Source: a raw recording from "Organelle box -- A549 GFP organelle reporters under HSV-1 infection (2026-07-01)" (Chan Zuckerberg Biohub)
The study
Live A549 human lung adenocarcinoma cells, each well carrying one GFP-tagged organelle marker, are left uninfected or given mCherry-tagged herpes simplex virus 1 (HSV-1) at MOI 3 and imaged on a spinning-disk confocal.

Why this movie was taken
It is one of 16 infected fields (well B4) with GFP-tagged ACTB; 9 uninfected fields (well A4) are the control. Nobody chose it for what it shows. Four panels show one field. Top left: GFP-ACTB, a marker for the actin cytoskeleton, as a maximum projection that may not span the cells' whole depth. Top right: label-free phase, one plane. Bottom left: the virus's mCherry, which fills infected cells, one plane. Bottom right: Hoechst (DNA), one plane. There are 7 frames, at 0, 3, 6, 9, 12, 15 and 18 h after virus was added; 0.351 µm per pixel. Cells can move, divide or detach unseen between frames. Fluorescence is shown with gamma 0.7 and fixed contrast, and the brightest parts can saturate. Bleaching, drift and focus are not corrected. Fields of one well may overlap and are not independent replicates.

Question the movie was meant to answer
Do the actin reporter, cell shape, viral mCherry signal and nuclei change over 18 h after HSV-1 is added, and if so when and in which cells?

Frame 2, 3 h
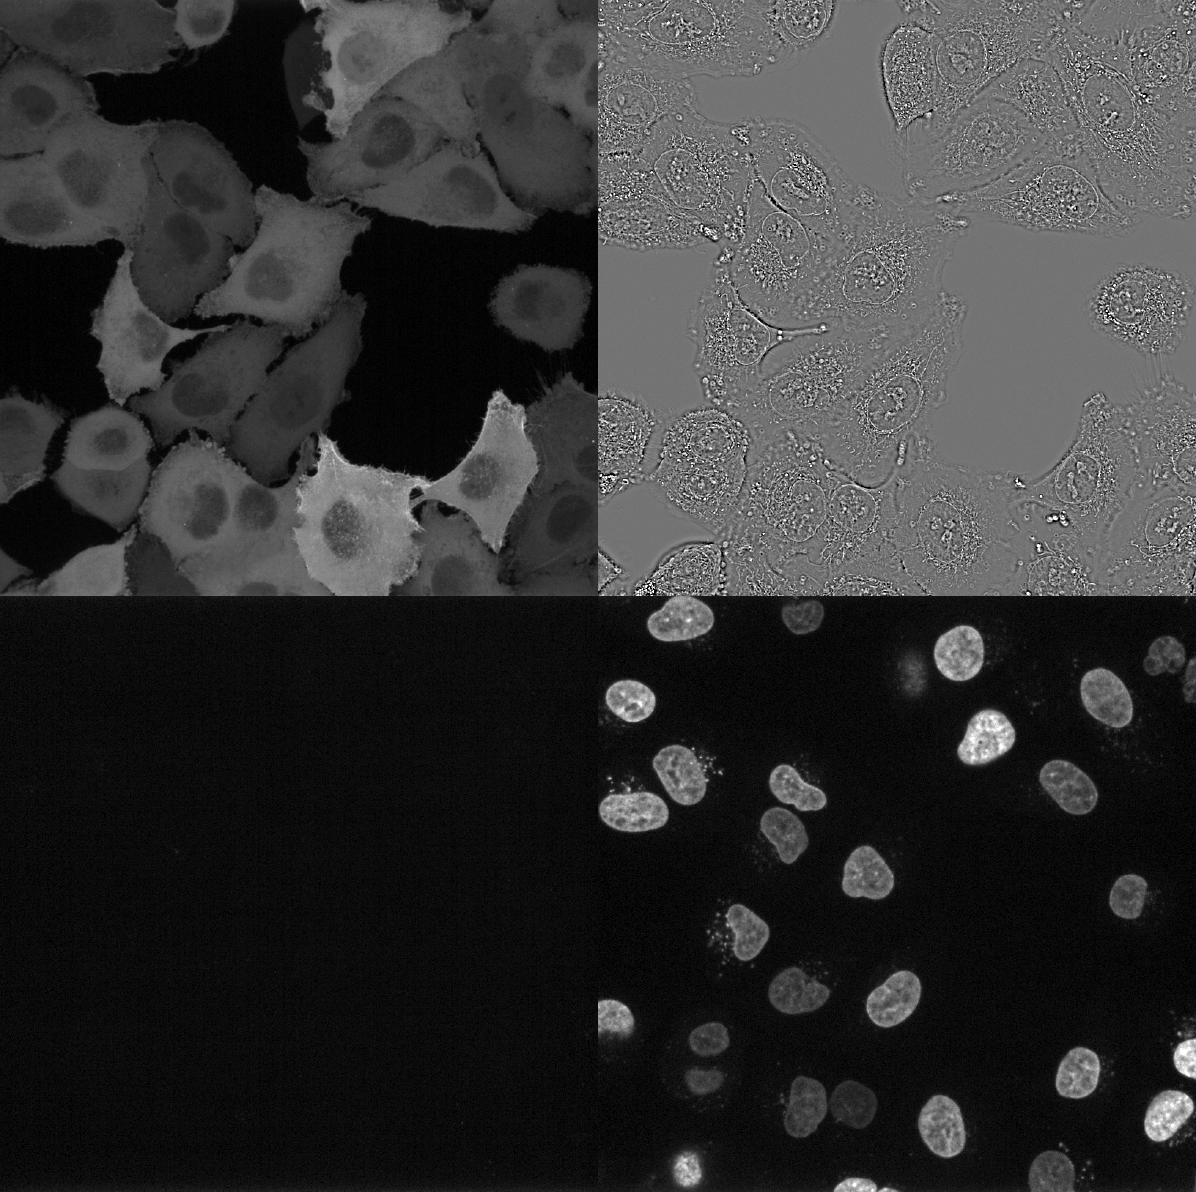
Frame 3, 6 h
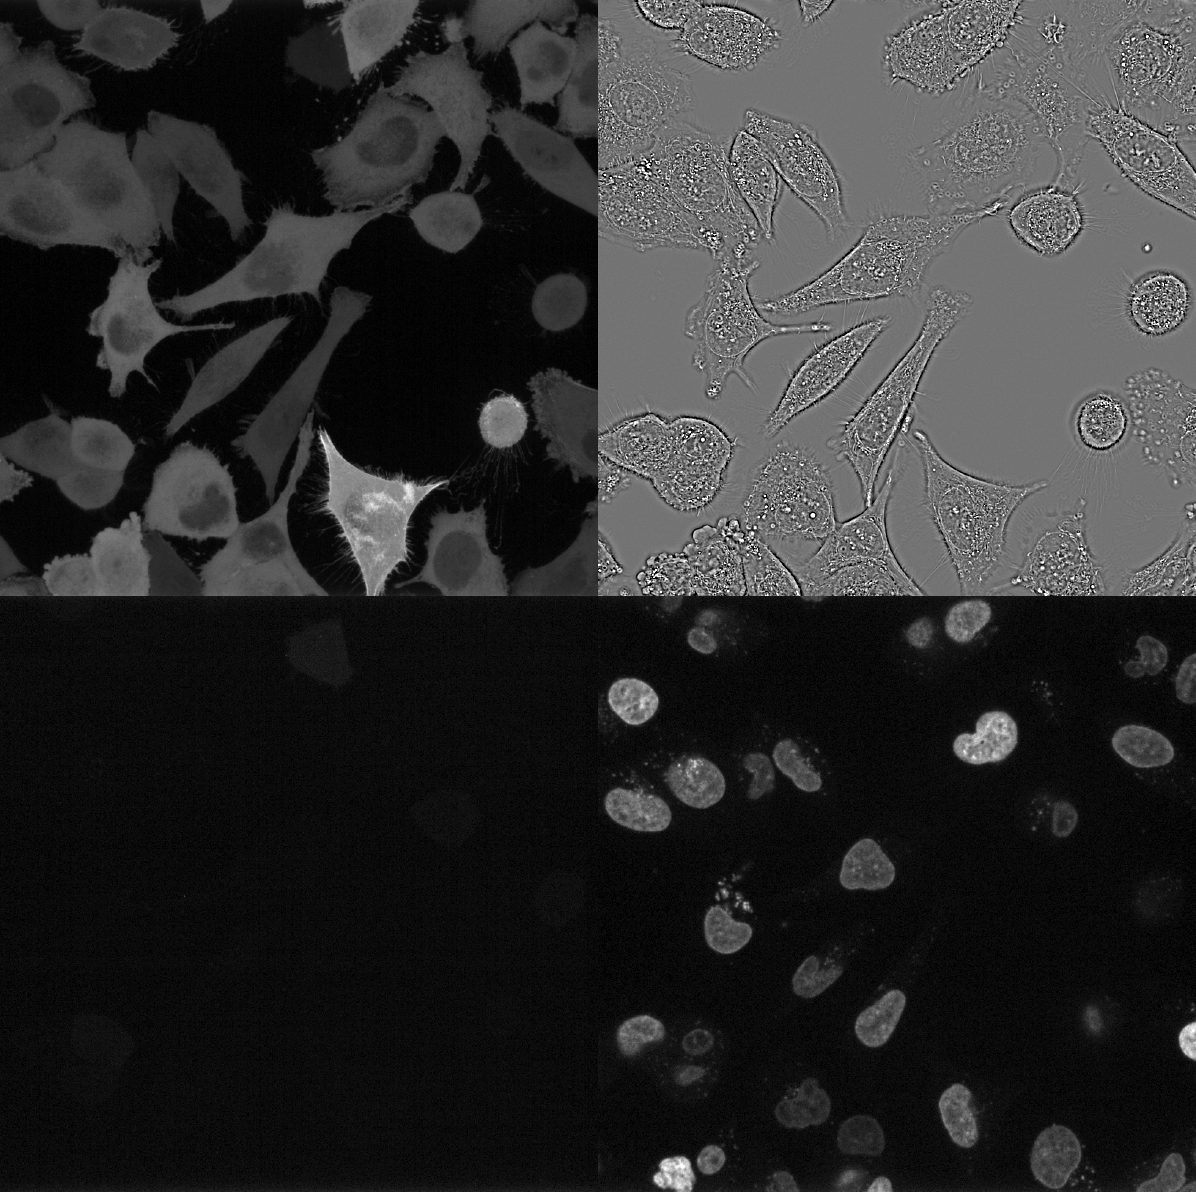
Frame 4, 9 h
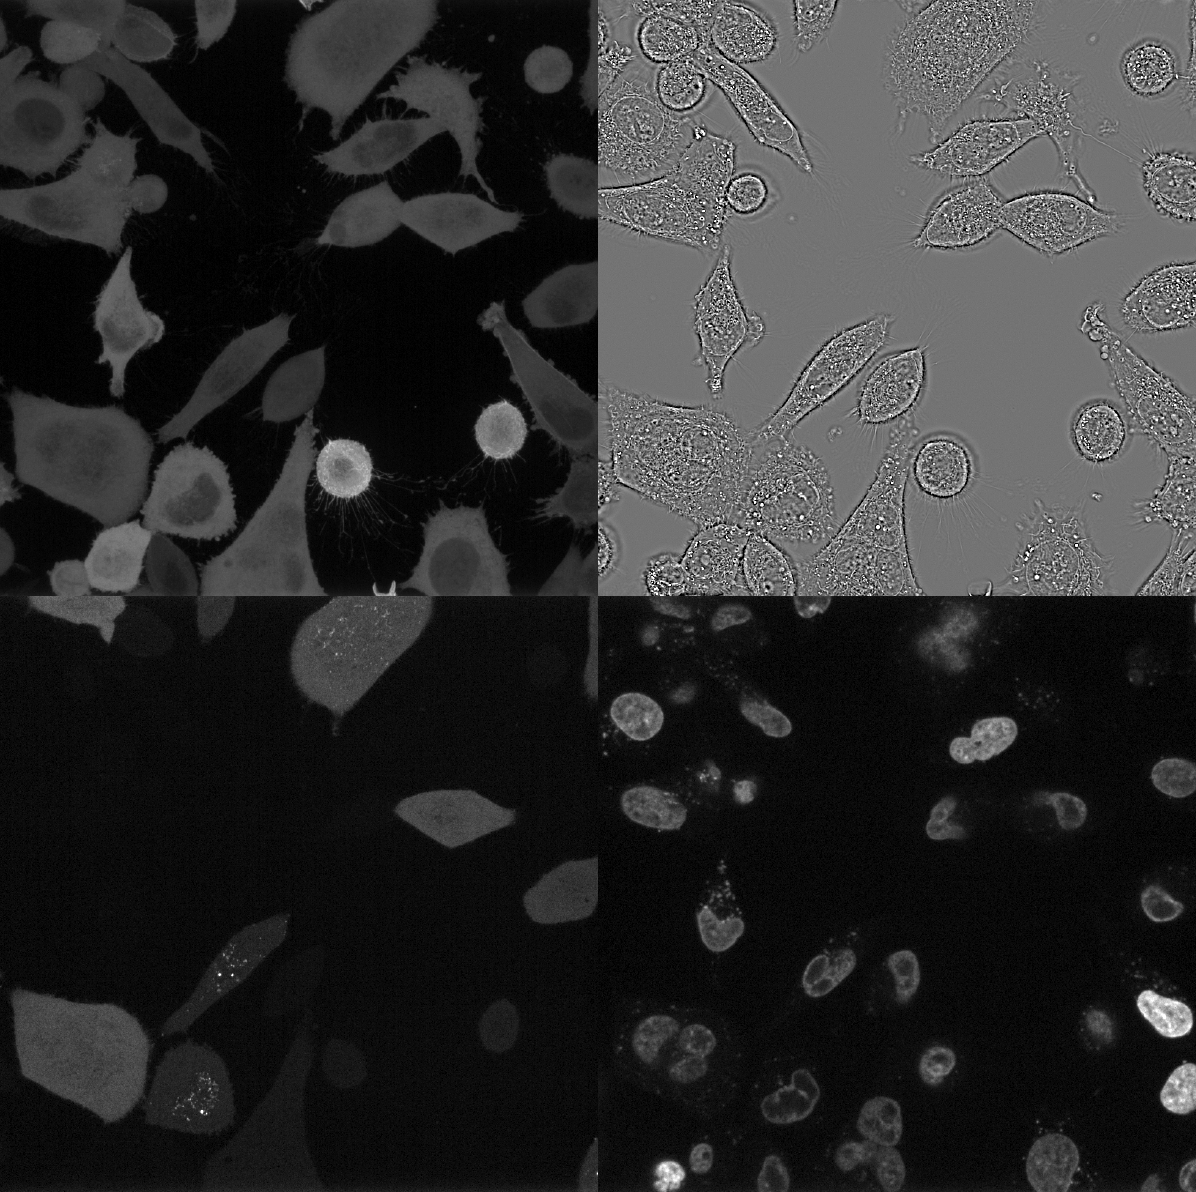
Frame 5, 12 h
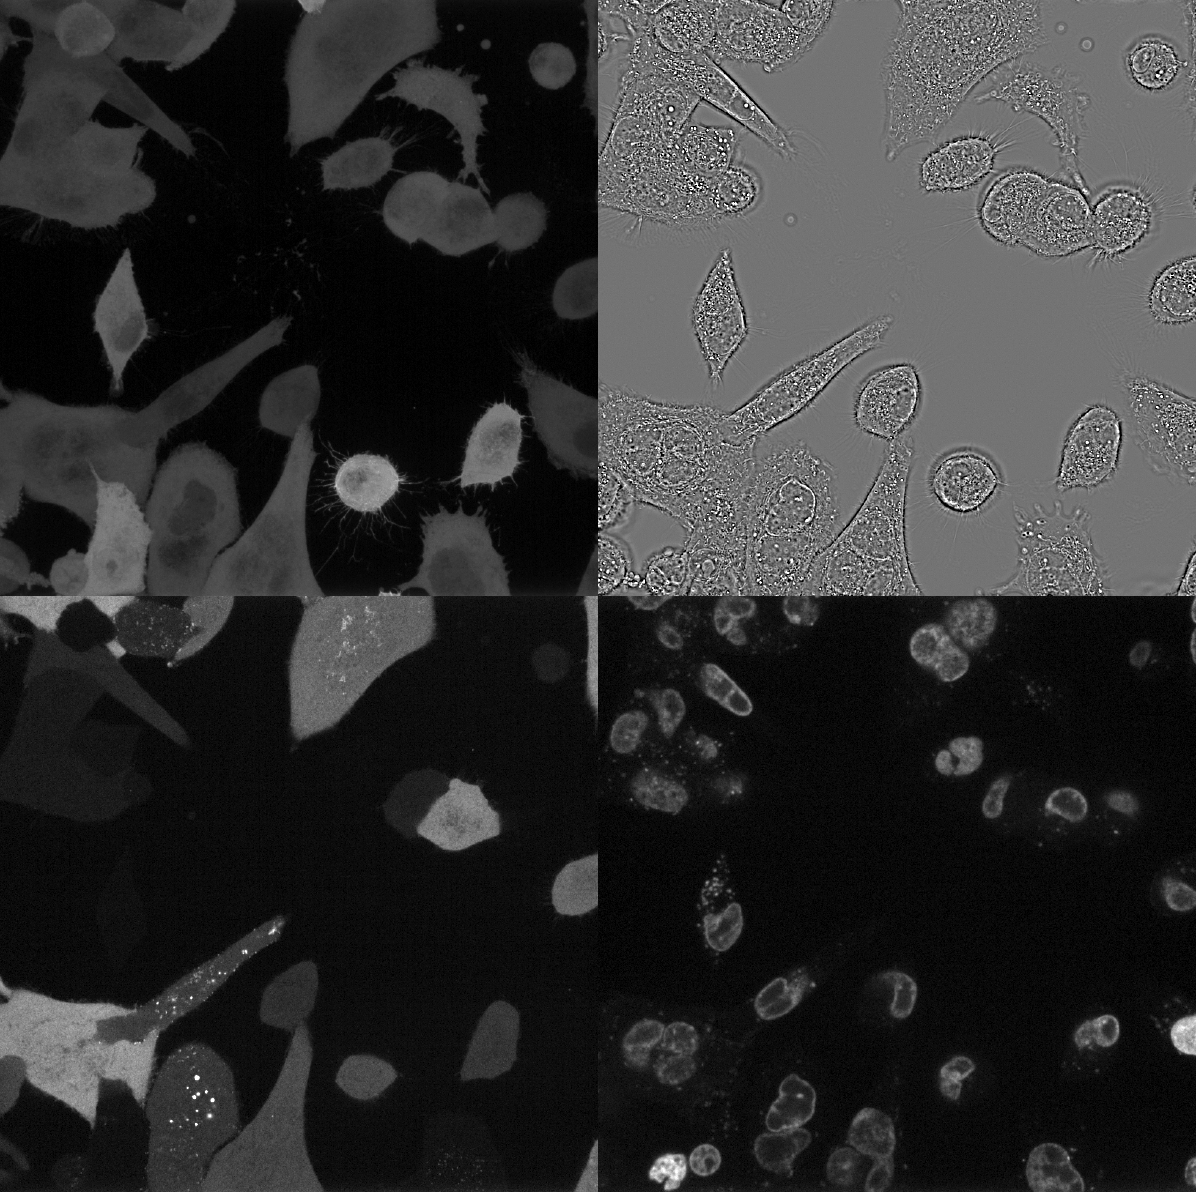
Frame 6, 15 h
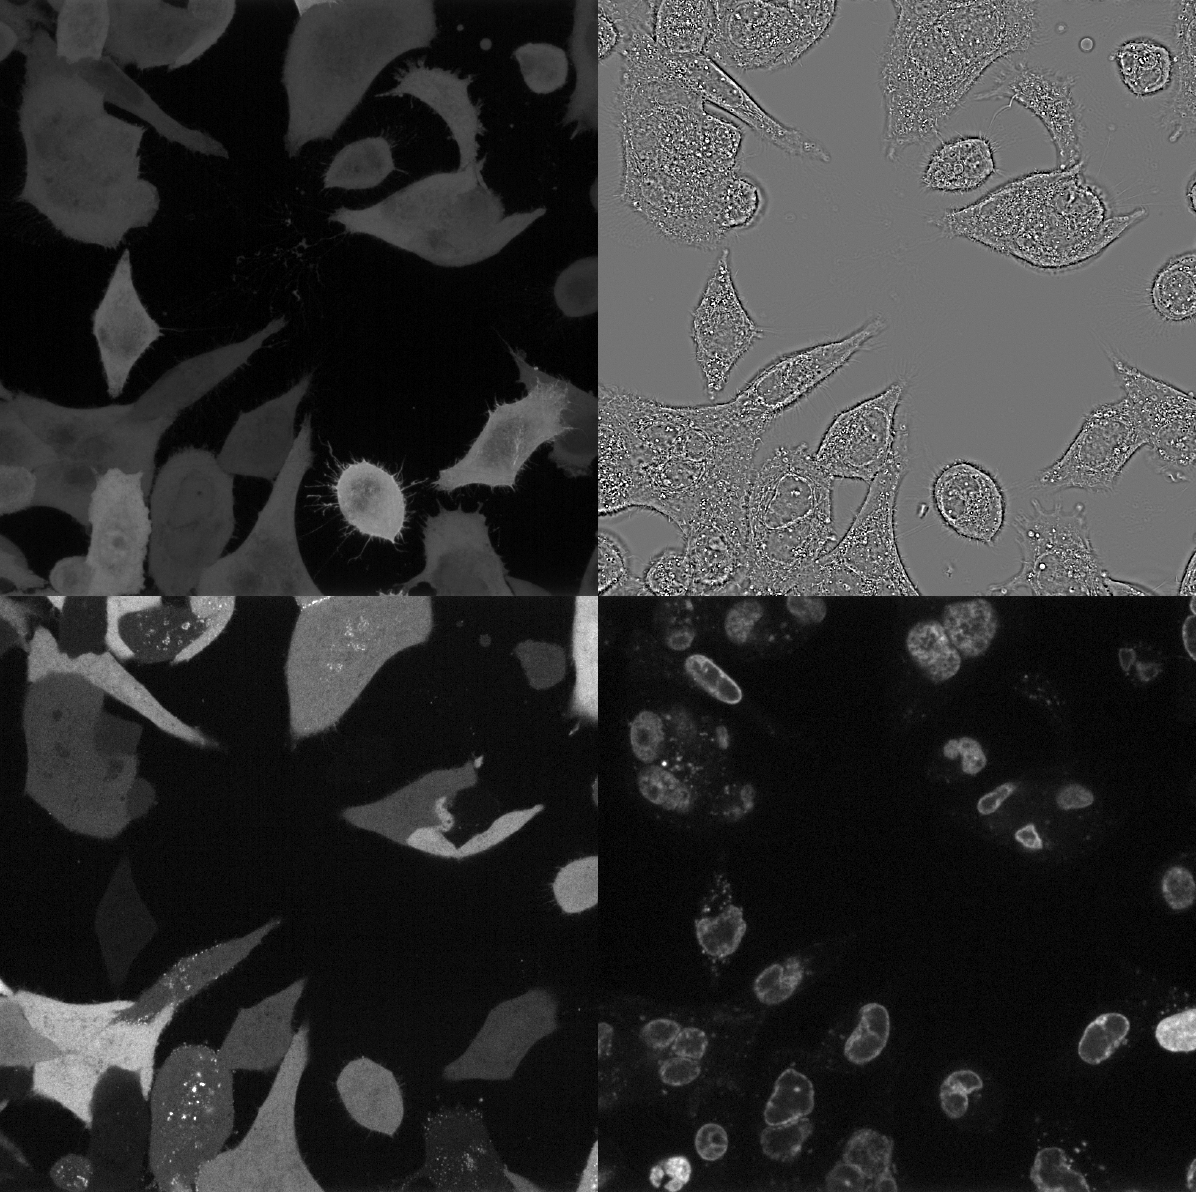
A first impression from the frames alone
Neighbouring cells probably fuse as early as 6–9 h. Three outlines with unequal GFP-ACTB at 6 h are replaced at 9 h by one flat body with nearly uniform GFP and mCherry around clustered nuclei. The dim polygonal cell and its brighter neighbour are replaced by one cell of intermediate GFP brightness. Unequal reporter expression acts as a natural mixing assay. HSV-1 glycoproteins can drive fusion, but extensive syncytia are usually a feature of particular strains, and the strain is not stated. The merging itself fell between frames.

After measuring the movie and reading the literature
Herpes-infected neighbours merge into one cell, 6–9 h
Between 6 and 9 hours after herpes virus was added, three sets of touching lung cells with different brightness each became one body of even, intermediate brightness, most likely because they fused, while nine other unequal sets of touching cells did not.

HSV-1 carries membrane-fusion proteins. Some strains and mutants make large syncytia, others few. Here A549 cells differ in GFP-actin and switch on viral mCherry at different times, so two labels can report shared cytoplasm.

What cannot be tested here comes first: no membrane stain, photobleaching, glycoprotein block, faster imaging or strain sequence. The mergers fell between 3-h frames.

Seen. Both events named by the first reader are present. At 6 h the left group has three outlines, GFP 179/153/112, with only two weakly mCherry-positive. At 9 h it is one body, GFP 130-152 and mCherry 145-175, with three nuclei continuing the earlier three. Its mean GFP of 133 (125 with a looser mask) is near the area-weighted 137 predicted by mixing. At the top, a dim mCherry-positive cell (GFP 48) beside a bright negative cell (243) becomes one body, GFP 149-168 and mCherry 156-170, with no step. GFP is a projection, but mCherry is one plane, so overlap in the projection does not explain both.

Count. Following unequal touching sets from 6 to 9 h by eye in four infected fields, 3 of 12 clearly merged: two here and one in B4_15; 5 of 14 if two probable B4_11 cases are added. In two uninfected fields it was 0 of 10. The clear-only contrast is not significant (p about 0.14), sets are not independent, and infection came from one well. B4_3 had none.

Against. Single reference cells changed GFP by -25 to +49% over the same interval; summed GFP was not conserved; the top pair's nuclei were blurred and its body is cut by the edge; a non-fused B4_11 pair had equal mCherry at 9 h; the B4_15 6-9 h event shows GFP mixing only, with a blebbing partner. A later B4_15 merger (12-15 h) lost its boundary but mCherry remained slightly unequal at 18 h.

Inferred. Fusion is the best account because two labels level and outlines vanish together, with nuclei kept in the left group. Viral causation is likely, from known biology and timing, but untested.

Literature. The record has no paper. The nearest opened paper, PMC5962101, finds drug-permitted HSV-1 fusion in Vero cells acting at 4-8 h and mutant-driven fusion without drug. Isolates differ in syncytium formation and syncytial variants arise on Vero passage. What remains new is a small live record in A549 of two-label mixing in some touching sets but not others. Sequencing gB and gK, imaging every few minutes and blocking gB or gH would decide strain, timing and cause.

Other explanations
1) One cell leaves or retracts and another spreads (about 5%). For: 3-h gaps, cells rounding and moving, field edge at the top pair, blurred nuclei there, GFP fluctuating by -25 to +49% in single cells. Against: three nuclei retained in the left group; no dim patch remains by the top pair; it would need GFP and mCherry to become uniform together.
2) Overlap in the GFP projection (about 2%). Against: mCherry is one plane and also has no step.
3) Failed division or pre-existing multinucleate cells: real (B4_15's dim cell is multinucleate at 3 h; clustered nuclei in controls). Nuclei alone prove nothing, but this does not mix unequal labels. The left upper/lower pair may be sisters.
4) Engulfment of a dying, blebbing cell: open for the B4_15 event only; does not fit the three intact nuclei of the left group.
5) Gap junctions or nanotubes (about 1%, established knowledge plus inference): the proteins are too large for gap junctions, and the outlines also vanish.
6) Fusion by input virions: expected earlier; not excluded.
7) Virus-independent fusion: 0 of 10 control contact sets, which does not exclude it statistically.

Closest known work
PMC5962101 (passages opened): nearest. Same: HSV-1, MOI up to 3, fusion tied to a 4-8 h window as structural proteins begin. Differs: Vero, salubrinal or syncytial mutant (gB A855V, 20% at 12 h without drug), endpoint scoring; gBsyn prefers uninfected partners, gKsyn infected ones.
PMC12499918 (passages opened): syncytial variants arise on Vero passage; gK variants form entry-mediated syncytia at high MOI. Vero, not A549 tracking.
PMC10675736 (passages opened): isolate HB94 strongly syncytial, HN19 little; Vero, MOI 0.01, 24 h, ZO-1 endpoint.
PMC10892784 (passages opened): hyperfusogenic ANG gB in a virus-free luciferase assay.
PMC13556964 (passages opened): review of syncytium-forming HSV-1.
PMC3698045 (passages opened): HSV-1 in A549; the search terms returned no syncytium passage.
PMC2453120, PMC3131258 (abstracts only, not opened): fusogenic oncolytic HSV-1.
Left as new: only this live, two-label record in A549.

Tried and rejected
Nuclear clustering alone: rejected, present in controls and at 3 h. GFP conservation: top-body masks joined neighbours (31,678 and 32,974 px), and left-body summed GFP rose about 27%. B4_15 area-weighted test failed: the bright cell's watershed flooded to 22,234 px. Level mCherry alone: rejected as proof, since the non-fused B4_11 upper-left pair read 288 vs 290 at 9 h and differed again later (1000, saturated, vs 665 at 18 h), while its GFP drew close (68 vs 80). B4_11 mergers kept as probable: fixed-point samples included overlaps (GFP 6-147), and body 2 was uneven at 9 h (GFP 88-129, mCherry 66-117). One B4_11 sample at 15 h missed the body. B4_3 trio: converging mCherry but distinct outlines and GFP, not counted. Several fixed-point control samples followed moving or dividing cells; one pair was stable. Bright touching control cells saturating together in A4_3 were uninformative. Radial Hoechst profiles were too noisy. Correction to my first version: reference cells' GFP was not stable.

